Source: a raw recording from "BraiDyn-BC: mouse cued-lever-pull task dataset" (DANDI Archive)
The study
Water-restricted, head-fixed mice were trained over 15 sessions to pull a lever with the right forelimb within 1 s of a tone and hold it for a water drop. Cortex-wide calcium imaging was combined with behavioural recording; the same mice were also imaged at rest and, after training, under anaesthesia with sensory stimulation.

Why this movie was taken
It is one of many task recordings, collected to relate cortical activity to movement and learning; the excerpt was not chosen for its content. Male VG1-GC#116 (VGluT1-Cre::Ai162, 110 days), awake, training day 7. GCaMP6s in excitatory neurons reports population calcium, not single cells, through intact skull. Olfactory bulbs top, visual cortex bottom, left hemisphere left. Left panel: blue-excited fluorescence, fixed contrast. Right: blue minus violet dF/F (brighter = more active), against each pixel's 25th percentile in this clip, -3.3% to +12.8%; some blood-flow signal remains on vessels. 199 frames, 0-59.4 s, about 0.3 s apart, each averaging 9 raw frames. Tones (0.2 s) at 3.8, 9.3 and 31.2 s, each followed by too short a pull, so no water; licks at 4.0-4.7, 9.5-10.0 and 31.4-32.1 s; many pulls also occur without a tone. Scale not recorded.

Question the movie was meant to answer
Does cortical activity change around tones, lever pulls, licks and body movements, and if so where and when?

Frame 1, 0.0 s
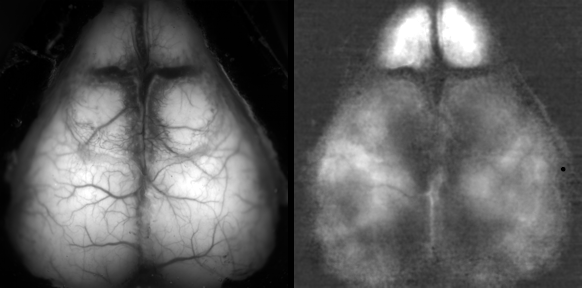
Excitatory neurons across the dorsal cortex and olfactory bulbs of this awake mouse carry GCaMP6s, which brightens when spiking and synaptic input raise calcium. Through intact skull, each point pools many cell bodies, dendrites and axons, and the slow indicator blurs events over hundreds of milliseconds. Frontal motor areas lie behind the bulbs, somatosensory cortex lateral and behind them, retrosplenial cortex along the posterior midline and visual cortex at the back. Thalamic input and long-range and callosal connections couple these areas; the left hemisphere chiefly controls and senses the right, lever-pulling forelimb. The recording asks how this network changes around tones, pulls and licks midway through training.

The cortex is already active before the first tone, not silent. Calcium is raised in an oblique band across left, probably somatosensory, cortex, with weaker patches at similar places on the right, while medial frontal and retrosplenial cortex stay near their low baseline. Limb or whisker movement could drive this pattern, but one frame cannot separate that from spontaneous activity. Both bulbs are strongly active, perhaps through sniffing or an odour acting on mitral and tufted cells. The bright midline streak follows the sagittal sinus, so it is probably residual blood signal, not neurons.

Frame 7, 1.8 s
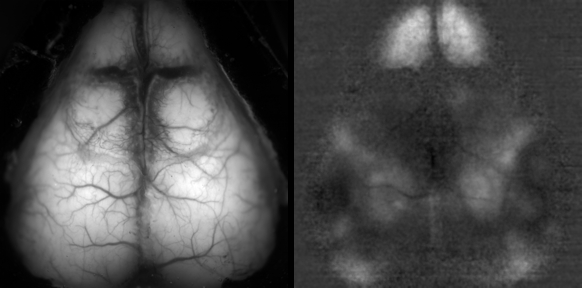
The cortex is winding down from its opening burst, about 2 s before the first tone, so no cue explains the change. On the left, the strongest calcium shifts within 0.6 s from the anterolateral band to a posteromedial patch, probably limb or trunk somatosensory cortex bordering parietal cortex, with an arm reaching posterolaterally. It then fades over about a second, probably as firing falls and GCaMP6s slowly releases calcium.

The right hemisphere's diffuse signal shrinks to a matching oblique strip and a rounded medial patch that outlasts its left counterpart. This growing symmetry fits shared thalamic or callosal drive. Lateral cortex between these zones, probably the whisker barrel field, goes quiet on both sides, while patches in posterolateral, probably visual, cortex emerge, first on the right. That argues against a uniform arousal or blood-volume change. A movement ending or spontaneous activity could produce this sequence. Both bulbs dim gradually but stay the most active region, as if olfactory drive is easing.

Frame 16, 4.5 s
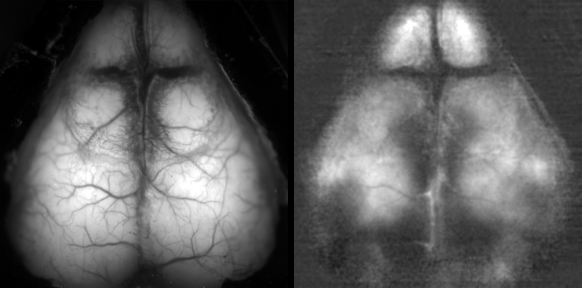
The cortex enters two overlapping waves of activity, and only the second follows the tone. From about 2.4 s, calcium climbs in left lateral somatosensory cortex, then by 3.0 s in limb and trunk areas of both hemispheres; it peaks near 3.3 s and is sagging by 3.9 s, as the visual patches fade. No lever pull was recorded before 4.0 s, so this first wave probably reflects other movement, such as whisking or a postural shift, or spontaneous activity.

By 4.2 s, after the 3.8 s tone and with licks and a pull bout both starting at 4.0 s, frontal motor cortex more than doubles its signal on both sides, having risen only weakly earlier. By 4.5 s frontal and somatosensory areas are jointly active, while a strip flanking the midline and much of posterior cortex stay low. Its bilateral spread suggests licking, body movement or arousal added to the right-forelimb command; sound, pull and licks are too close to separate. Both bulbs recover from their dimming, perhaps with renewed sniffing. The sharp sinus and skull-edge lines at 4.2 s probably mark blood signal or slight brain movement, not neurons.

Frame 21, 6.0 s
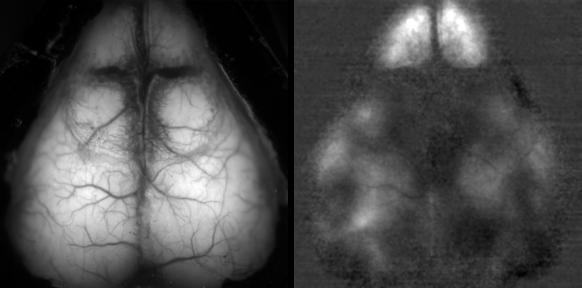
The cortex is shutting down its post-tone wave in sequence, front before back. Frontal motor cortex peaks at 4.5-4.8 s, as the licks end (4.7 s), then loses calcium steadily on both sides, to a little over half by 5.4 s and about a quarter by 6.0 s. Limb and trunk somatosensory cortex stays strongly active through 5.4 s, when the pull bout ends, and collapses mainly between 5.7 and 6.0 s. Frontal activity thus fades with the licks and limb activity with the pull, as if tongue and jaw drive ends first while forelimb and postural movement, and the touch it evokes, continues; in other work a frontal tongue-jaw area controls licking (PMC6859494). Slow GCaMP6s decay alone should not produce this order.

What remains is patchy: a left anterolateral spot, lateral strips on both sides and a left posterolateral focus, with a rounded medial patch on the right. The left focus resembles the posterolateral arm seen near 1.8 s, perhaps a recurring way for activity to subside, though a new movement is possible. The bulbs stay strongly active throughout, so their drive, probably sniffing or odour, outlasts this cortical decline.

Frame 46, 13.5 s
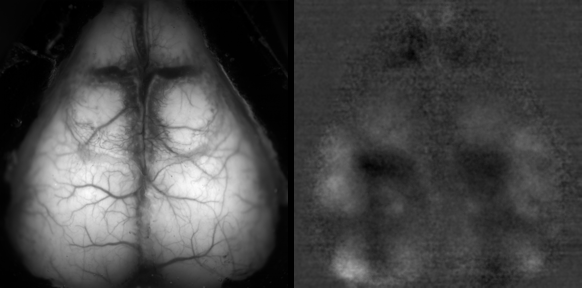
The cortex repeats its tone-period wave, now from a quieter start, and returns to a contrasting resting pattern. By 7.2 s limb and trunk somatosensory cortex falls to its low level on both sides while a left posterior, probably visual, focus stays active. At 8.4 s paired lateral foci join, the left still growing at 8.7 s, probably barrel cortex driven by whisking or spontaneous thalamocortical activity.

Limb cortex starts to leave its low at 9.0 s and is active on both sides by 9.3 s, around the second tone (9.3 s) and the start of licks and pulling (9.5 s), so the first part may be preparation rather than a response to sound. Frontal cortex joins by 9.6 s, peaks at 9.9 s and wanes after the last lick (10.0 s). Limb and trunk areas persist while pulling lasts (to 11.5 s) and are low by 12.3 s, so frontal activity again fades with the licks and limb activity with the pull. At 13.5 s lateral and visual patches return over quiet limb cortex, suggesting alternating body-engaged and quiet states, though residual blood signal may deepen the lows.

The bulbs dim by 7.2 s, recover by 9.6 s and fade again by 13.5 s, so they probably share movement, sniffing or arousal drive with the cortex.

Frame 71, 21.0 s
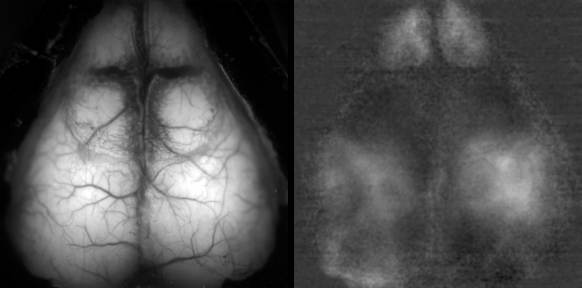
The cortex keeps cycling between posterior and somatosensory activity with no tone or lick, but now alongside uncued lever pulls. Visual cortex of both hemispheres climbs from 13.8 s and surges at 14.4 s, strongest on the right and reaching medially into probable retrosplenial cortex, just before a brief pull (14.6-14.9 s) and while limb areas and bulbs stay low. Arousal, an eye or postural movement, or spontaneous drive could cause this; sharp vessel and skull-edge lines suggest slight brain motion, but they cannot explain so broad a signal.

Limb-trunk cortex and the bulbs rise from 15.0 s and stay active through the next pull bout (16.0-17.5 s), with visual cortex now low. Activity curves around a quieter lateral zone, probably barrel cortex, at 17.4 s, then collapses by 18.6 s, about a second after pulling stops, sparing a right posterolateral focus. By 19.8 s frontal and lateral patches replace it, before bulbs and somatosensory cortex return at 21.0 s during a third bout (20.4-21.2 s). Limb activity therefore accompanies pulling, probably as movement and touch feedback.

Frontal cortex joins these waves only weakly, consistent with its stronger earlier recruitment reflecting licking or cued action. The right-sided bias at 21.0 s argues against right-forelimb input alone, and the active left posterior rim shows the alternation is not strict.

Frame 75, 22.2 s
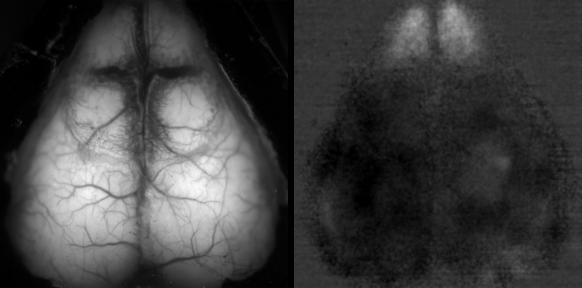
The somatosensory wave peaks at the end of an uncued pull bout (20.4-21.2 s) and then shuts down across nearly the whole cortex within a second, with no tone or lick. Right limb and trunk cortex strengthens until 21.3 s while its left counterpart, opposite the pulling forelimb, is already weakening, so the hemispheres share the event but not its strength or timing. A left-sided body movement accompanying the pull or uneven spontaneous drive could cause this.

At 21.6 s left lateral, probably barrel, cortex goes quiet first, leaving activity curved around it in limb and trunk areas, much as at 17.4 s. By 21.9 s the left side keeps only a faint posterolateral strip, and by 22.2 s the right keeps a weak central patch with a small focus. Most cortex now sits below its reference level, suggesting broadly reduced firing, perhaps exaggerated by delayed blood-volume change.

The bulbs brighten by 21.3 s and stay active, so continued sniffing, or slower decay, probably sustains them: whatever drive they share with cortex, their activity need not end with it.

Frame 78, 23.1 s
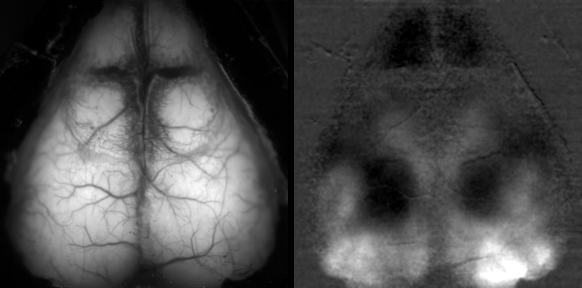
The cortex rebounds from its widespread low into the posterior-active state, much like the surge at 14.7 s and again with no tone or lick. Left lateral, probably barrel, cortex recovers first, by 22.5 s, and its right counterpart follows by 22.8 s. Right visual cortex, where a faint focus survived the shutdown, leads the left and climbs steeply to become the most active area at 23.1 s, with activity reaching medially toward retrosplenial cortex.

Limb and trunk cortex is left out: its right patch fades into a low oval matching the left, so excitation is redistributed rather than raised everywhere. Weak paired medial frontal patches also appear. Visual input, whisking or spontaneous thalamocortical activity could drive this, with callosal coupling helping the left side follow.

The bulbs lose most of their signal between 22.2 and 22.5 s, then fall below baseline. This weakens my slower-decay explanation; sniffing drive probably stopped abruptly, although blood signal or slight brain motion may sharpen the drop.

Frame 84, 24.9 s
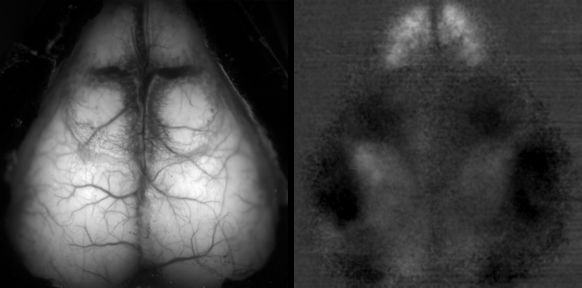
The cortex leaves its posterior-active state and returns to weak limb-trunk activity around a brief uncued pull (23.8-24.0 s), the same alternation as near 14.4-15.9 s. Visual cortex peaks only briefly: by 23.4 s its strong right focus has collapsed, faster than GCaMP6s decay alone would readily explain, so slight brain motion or blood signal probably sharpened the peak. Medial and lateral visual patches then outlast the strip between them, suggesting that separate visual areas disengage at different times.

Limb and trunk cortex first sinks further, and by 23.7 s the low has engulfed lateral, probably barrel, cortex on both sides. Limb areas recover by 24.3 s, just after the pull, while lateral cortex stays low. The left limb patch, opposite the pulling forelimb, becomes strongest at 24.6 s, well above its right counterpart, which fits touch and movement feedback from that limb, though uneven spontaneous drive is possible. Frontal cortex stays below its reference, so one brief pull need not engage it visibly.

The bulbs climb from 23.7 s and are clearly active by 24.3 s, slightly before the limb patch stands out, so sniffing or arousal probably accompanies the movement.

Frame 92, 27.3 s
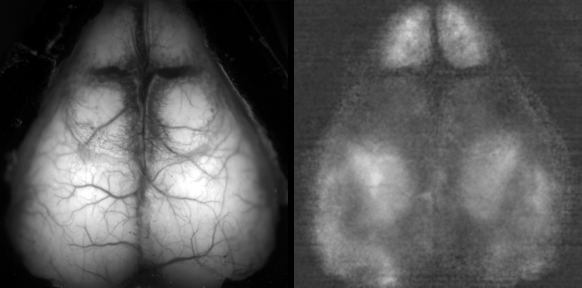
The cortex falls into another widespread low, then rebuilds a bilateral body-engaged state around an uncued pull bout that starts at 26.9 s. By 25.2 s the left limb patch is fading and the bulbs have lost most of their signal, too abruptly for GCaMP6s decay alone, so blood or motion signal probably sharpens that drop. By 25.5 s the low has spread from lateral, probably barrel, cortex into limb-trunk areas, most deeply on the right.

Recovery starts weakly in frontal cortex at 26.1 s, then along an oblique left somatosensory strip and the right lateral margin by 26.4 s, while the bulbs remain low. This precedes the pull, so it may reflect preparation, whisking or spontaneous drive. By 27.0 s, with the pull under way, the bulbs, lateral rims and posterior cortex are active, and limb-trunk cortex becomes dominant at 27.3 s, strongest on the left. That bias fits movement and touch of the right forelimb, while the bilateral spread suggests wider body movement or arousal. Limb and left posterior activity now coexist, so these states can overlap.

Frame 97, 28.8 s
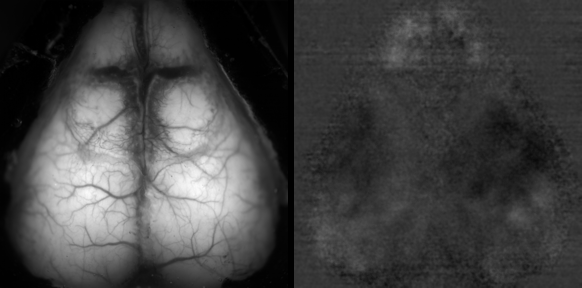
The body-engaged state peaks as the uncued pull bout ends (27.6 s) and then collapses across both hemispheres within about a second, with no tone or lick. Limb-trunk cortex strengthens until 27.6-27.9 s, strongest on the left, while activity curves around a quieter, probably barrel, zone. The left posterior, probably visual, focus fades meanwhile and is below reference by 28.2 s, so the overlap of states was only a brief handover.

By 28.2 s the left anterolateral patch weakens while the posterior arm stays strong, and at 28.5 s a posterolateral strip is the main left remnant. This repeats the front-to-back retreat seen near 1.8 and 22 s. Its start as pulling stops fits ordered sensory feedback while the body settles, though a favoured route through connected somatosensory and parietal areas could give the same order.

At 28.8 s anterolateral somatosensory cortex lies below reference, more deeply on the right, sparing a small right posterolateral focus. The bulbs hold until 28.2 s, then drop sharply by 28.5 s together with limb cortex, so unlike at 22.2 s they do not outlast it. Delayed blood signal may exaggerate these lows.

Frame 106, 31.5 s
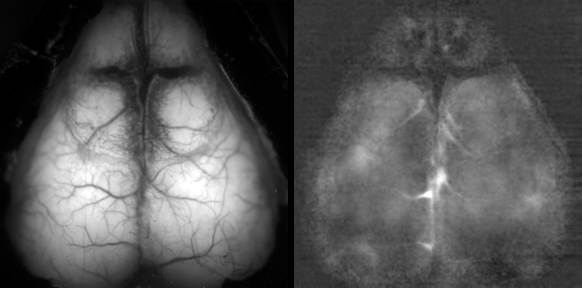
The cortex broadly re-engages after the third tone, this time from a quiet frontal start. After 28.8 s the right anterolateral low deepens, then frontal cortex recovers weakly on both sides with a left lateral focus by 29.7 s. At 30.0 s activity encircles a quiet right patch, probably limb-trunk cortex, and flanks the midline near retrosplenial cortex. It contracts to a right posterolateral focus overlapping probable barrel cortex, strongest at 30.6-30.9 s and still present at 31.2 s, when the tone sounds and most cortex is low. No pull was recorded in this stretch, so such local activity does not need the lever; whisking or spontaneous drive could cause it.

By 31.5 s, as licking (31.4 s) and pulling (31.5 s) begin, frontal and somatosensory areas brighten together in both hemispheres, so this rise starts around or after the tone, more clearly than at 9.6 s. Sound, pull and licking remain inseparable. A left focus, faint beforehand, strengthens and may be forelimb cortex. Sharp sinus and vessel signals indicate residual blood signal, which probably inflates the broad rise.

The bulbs fall below reference by 29.1 s and stay there through 30.0 s while cortex recovers, further evidence that their drives can separate.

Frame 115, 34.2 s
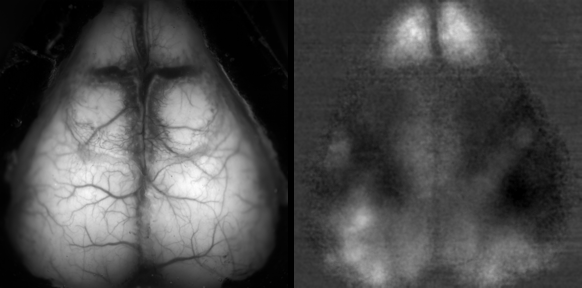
The post-tone wave peaks and then retreats into posterior cortex. Frontal and somatosensory areas strengthen on both sides to a peak at 32.1-32.4 s, around the last lick (32.1 s) and within the pull bout (31.5-32.7 s). The sinus and vessel signal has passed its own peak by then, so the late rise is probably mainly neuronal. Paired lateral foci, probably face or mouth somatosensory cortex, fit licking, while a strip flanking the midline stays lower.

By 33.0 s frontal activity has fallen below half its peak, leaving a right limb-trunk patch and an intense left posterolateral focus, probably parietal or higher visual. The right patch fades by 33.6 s, but the left focus persists, again the front-first retreat, perhaps sustained by feedback or recurrent firing. At 34.2 s limb and lateral cortex are below or near reference, while visual areas and a faint medial frontal strip are active.

The bulbs barely rise during the wave and then climb steadily, most of it after licking ends, to a high level by 34.2 s, perhaps as sniffing resumes. They are then active beside visual cortex, so my pairing of bulbs with body-engaged states is not a rule.

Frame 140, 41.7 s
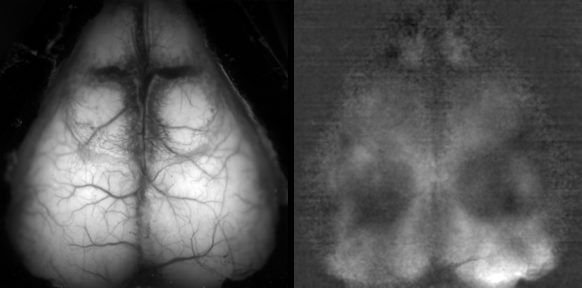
The cortex runs through two more rounds of body-engaged and posterior activity, with no tone or lick but with two uncued pulls. Lateral foci and a right oblique strip join the left posterolateral focus by 35.4 s. Limb-trunk cortex peaks at 36.0 s, just after a brief pull (35.7 s), and by 36.6 s curves around quiet left, probably barrel, cortex while frontal areas stay low. At 37.8 s visual cortex dominates instead, most strongly on the right.

By 39.3 s, just after a second pull (38.3-38.9 s), somatosensory areas are active on both sides, strongest in left anterolateral and limb cortex, opposite the pulling forelimb. Movement and touch of that limb plus wider movement or arousal could drive this. Frontal cortex joins at only about a third of its level in the last tone-and-lick wave, so a pull alone recruits it modestly. By 40.5 s a left anterior focus outlasts posterolateral cortex, now below reference, so the front-first retreat is not universal.

At 41.7 s visual and probable retrosplenial cortex surge around low limb-trunk ovals, again right-biased, which suggests a recurring network state. The bulbs are low in both posterior surges and active at 36.6 and 39.3 s, so their pairing with body-engaged states remains a tendency.

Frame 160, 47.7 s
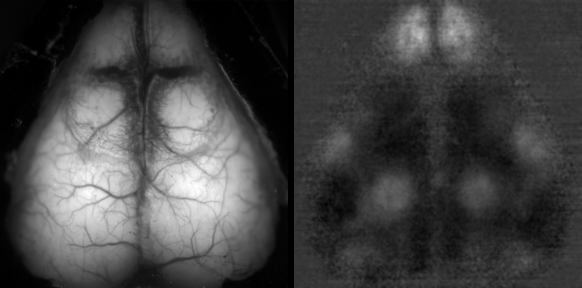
The cortex completes another posterior-to-limb switch, then breaks into paired somatosensory foci, with no tone or lick. The visual and retrosplenial surge peaks at 42.0 s, just as an uncued pull bout starts (42.1-43.2 s). By 42.6 s the bulbs and limb cortex engage while visual activity lingers. Left limb activity, strongest anterolaterally in probable forelimb cortex during the pull, shifts to a rounded posteromedial patch by 43.8 s, matched on the right and probably hindlimb-trunk cortex. Forelimb input giving way to postural feedback could produce this order, though spontaneous spread is possible.

By 44.7 s the wave has collapsed, the bulbs are low and probable barrel cortex is deeply quiet on both sides. Frontal cortex then rises weakly on both sides from 45.3 s, and barrel areas follow, the right one as a compact focus by 45.6 s that peaks at 46.5 s with a brief pull (46.5-46.7 s), above a weaker left focus. This order fits whisking begun before the pull, with extra left-whisker touch or movement; in other work whisker motor cortex firing rises before whisking (PMC5196025).

At 47.7 s that focus is gone. Bilateral hindlimb-trunk and anterolateral, probably face, foci stand out while most other cortex lies below reference and the bulbs are active, so bulb drive can accompany very restricted cortical activity.

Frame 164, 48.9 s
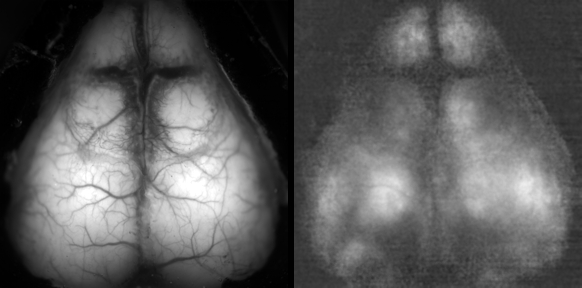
The cortex builds from isolated somatosensory foci into a broad bilateral wave as an uncued pull bout begins (48.3 s), with no tone or lick. The anterolateral, probably face, foci hold through 48.0 s and fade by 48.3 s, while the hindlimb-trunk foci persist. A left lateral focus, probably barrel cortex, appears at 48.3 s with only a faint right counterpart. By 48.6 s both barrel areas and the left hindlimb-trunk patch strengthen, so excitation recruits around existing foci rather than starting everywhere at once.

At 48.9 s the left hindlimb-trunk and right barrel areas are the most active, and medial frontal cortex joins, more strongly on the right. In other work, barrel cortex densely innervates whisker motor cortex, whose inactivation suppresses the start of whisking (PMC5196025), so whisking with a postural shift during the pull could explain this pattern. Frontal and barrel areas rise within a frame of each other, so which leads is not resolved. Barrel cortex need not fall quiet during limb waves, as earlier ones suggested. Medial visual cortex stays low beside a persistent left posterolateral focus. The bulbs' one-frame dip at 48.3 s is too brief to interpret.

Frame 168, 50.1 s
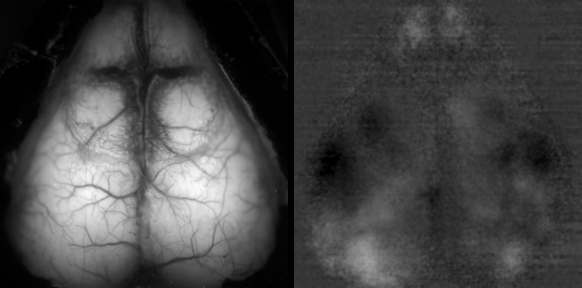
The broad somatosensory wave peaks as the uncued pull bout ends (49.1 s) and then drains toward posterior cortex within about a second, with no tone or lick. At 49.2 s right barrel and limb-trunk areas merge into one strong active zone while the bulbs brighten. The left hemisphere already retreats: its lateral activity moves backward, and by 49.5 s its hindlimb-trunk patch shrinks posterolaterally. By 49.8 s most somatosensory cortex has collapsed.

At 50.1 s anterolateral and probable barrel cortex lie below or near reference on both sides, while posterolateral, probably visual, foci remain, stronger on the left; the right one stands out only from 49.8 s. This supports the front-to-back retreat as movement-related drive ends, perhaps through connected parietal and visual areas. Right medial frontal cortex lingers faintly, so the order is not uniform. Darkening along the sinus and a draining vessel suggests blood signal, which may deepen the lows. The bulbs hold through 49.5 s and fade by 50.1 s, roughly with the cortex, consistent with shared sniffing or arousal drive.

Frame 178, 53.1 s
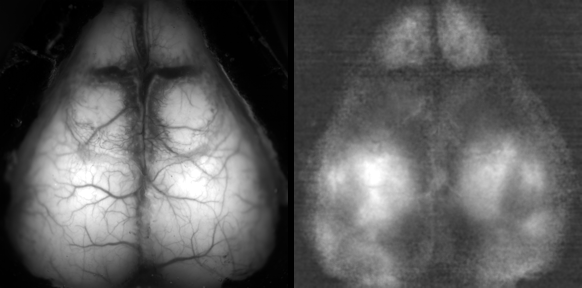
The cortex passes from a posterior-active state through lateral cortex into a strong bilateral limb-trunk wave as an uncued pull bout starts (52.5 s), with no tone or lick. Visual cortex is active on both sides by 50.7-51.0 s, with a right medial frontal patch, while the bulbs plunge below reference. By 51.6 s, activity also flanks the midline around low limb-trunk ovals.

Excitation then moves laterally: by 52.2 s, before the pull, probable barrel areas are active in both hemispheres with a right posterolateral focus, and left visual cortex has dropped. Limb-trunk cortex rises with the pull at 52.5 s, and both sides are intense by 53.1 s, strongest on the left, opposite the pulling forelimb. Whisking before the forelimb movement could produce this order, as could spontaneous spread. Frontal activity stays weak although the lever is being pulled, so a pull need not recruit it as tone-and-lick episodes do, and the limb signal probably carries much movement and touch feedback.

The bulbs begin recovering at 52.5 s and are fully active by 53.1 s, alongside limb rather than barrel activity, which fits shared sniffing or arousal drive. Sinus and vessel signals reverse too, so blood or motion probably exaggerates the swing.

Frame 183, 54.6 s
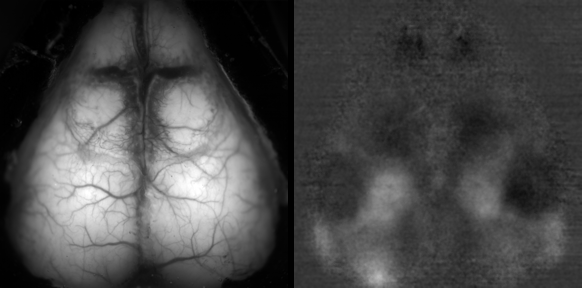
The bilateral limb-trunk wave peaks and then contracts in an ordered way as the uncued pull bout ends (53.6 s), with no tone or lick. Limb-trunk cortex stays intense through 53.7 s, while frontal cortex joins only weakly at 53.4 s. By 53.7 s left probable barrel cortex has dropped out, leaving activity curved around it from anterolateral cortex to a posterolateral arm; the right shows a similar, fainter arc by 54.0 s. Intracortical inhibition or loss of whisker input could quiet this zone.

Frontal cortex fades to about its reference by 54.3 s, its central part slightly below it, and anterolateral activity goes next. By 54.6 s hindlimb-trunk patches, posterolateral rims and a left posterior, probably visual, focus remain. This supports the front-first retreat, and its near symmetry suggests shared callosal or thalamic coordination, perhaps with postural feedback sustaining the hindlimb-trunk patches.

The bulbs strengthen until 53.7 s, weaken by 54.0 s, then plunge below reference between 54.3 and 54.6 s. Sniffing drive may have stopped, but GCaMP6s decay alone is too slow, so blood or motion signal probably sharpens the drop.

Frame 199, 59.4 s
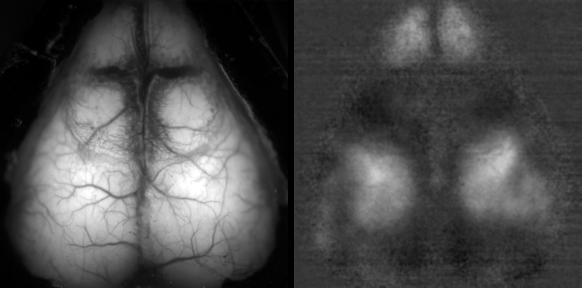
The cortex briefly re-engages around an uncued pull (55.1-55.5 s), then repeats the posterior-to-barrel-to-limb sequence of 50.7-53.1 s around another (58.2-58.4 s), with no tone or lick. By 55.5 s limb-trunk cortex and the bulbs are active around quiet barrel zones, but by 56.1 s activity contracts toward right, probably visual, cortex, which peaks at 56.7 s as the bulbs fade. At 57.0 s medial frontal cortex rises weakly on both sides. By 57.6-57.9 s barrel foci join it, strongest on the right, while hindlimb-trunk cortex is low. Frontal-before-barrel order, both ahead of the pull, fits motor-led whisking that precedes forelimb movement, as near 46 s, though spontaneous spread is possible.

The bulbs, deeply low at 57.9 s, recover by 58.5 s, just after the pull starts, during a diffuse cortical rise, and at 59.4 s accompany strong bilateral limb-trunk activity while frontal and visual areas are low. Because the right side is as strong as the left, postural feedback, bilateral movement or arousal probably adds to right-forelimb signals. Cortical activity does rise around the tones and licks, but limb waves also accompany pulls without them; only frontal cortex was clearly stronger in the tone-and-lick episodes.

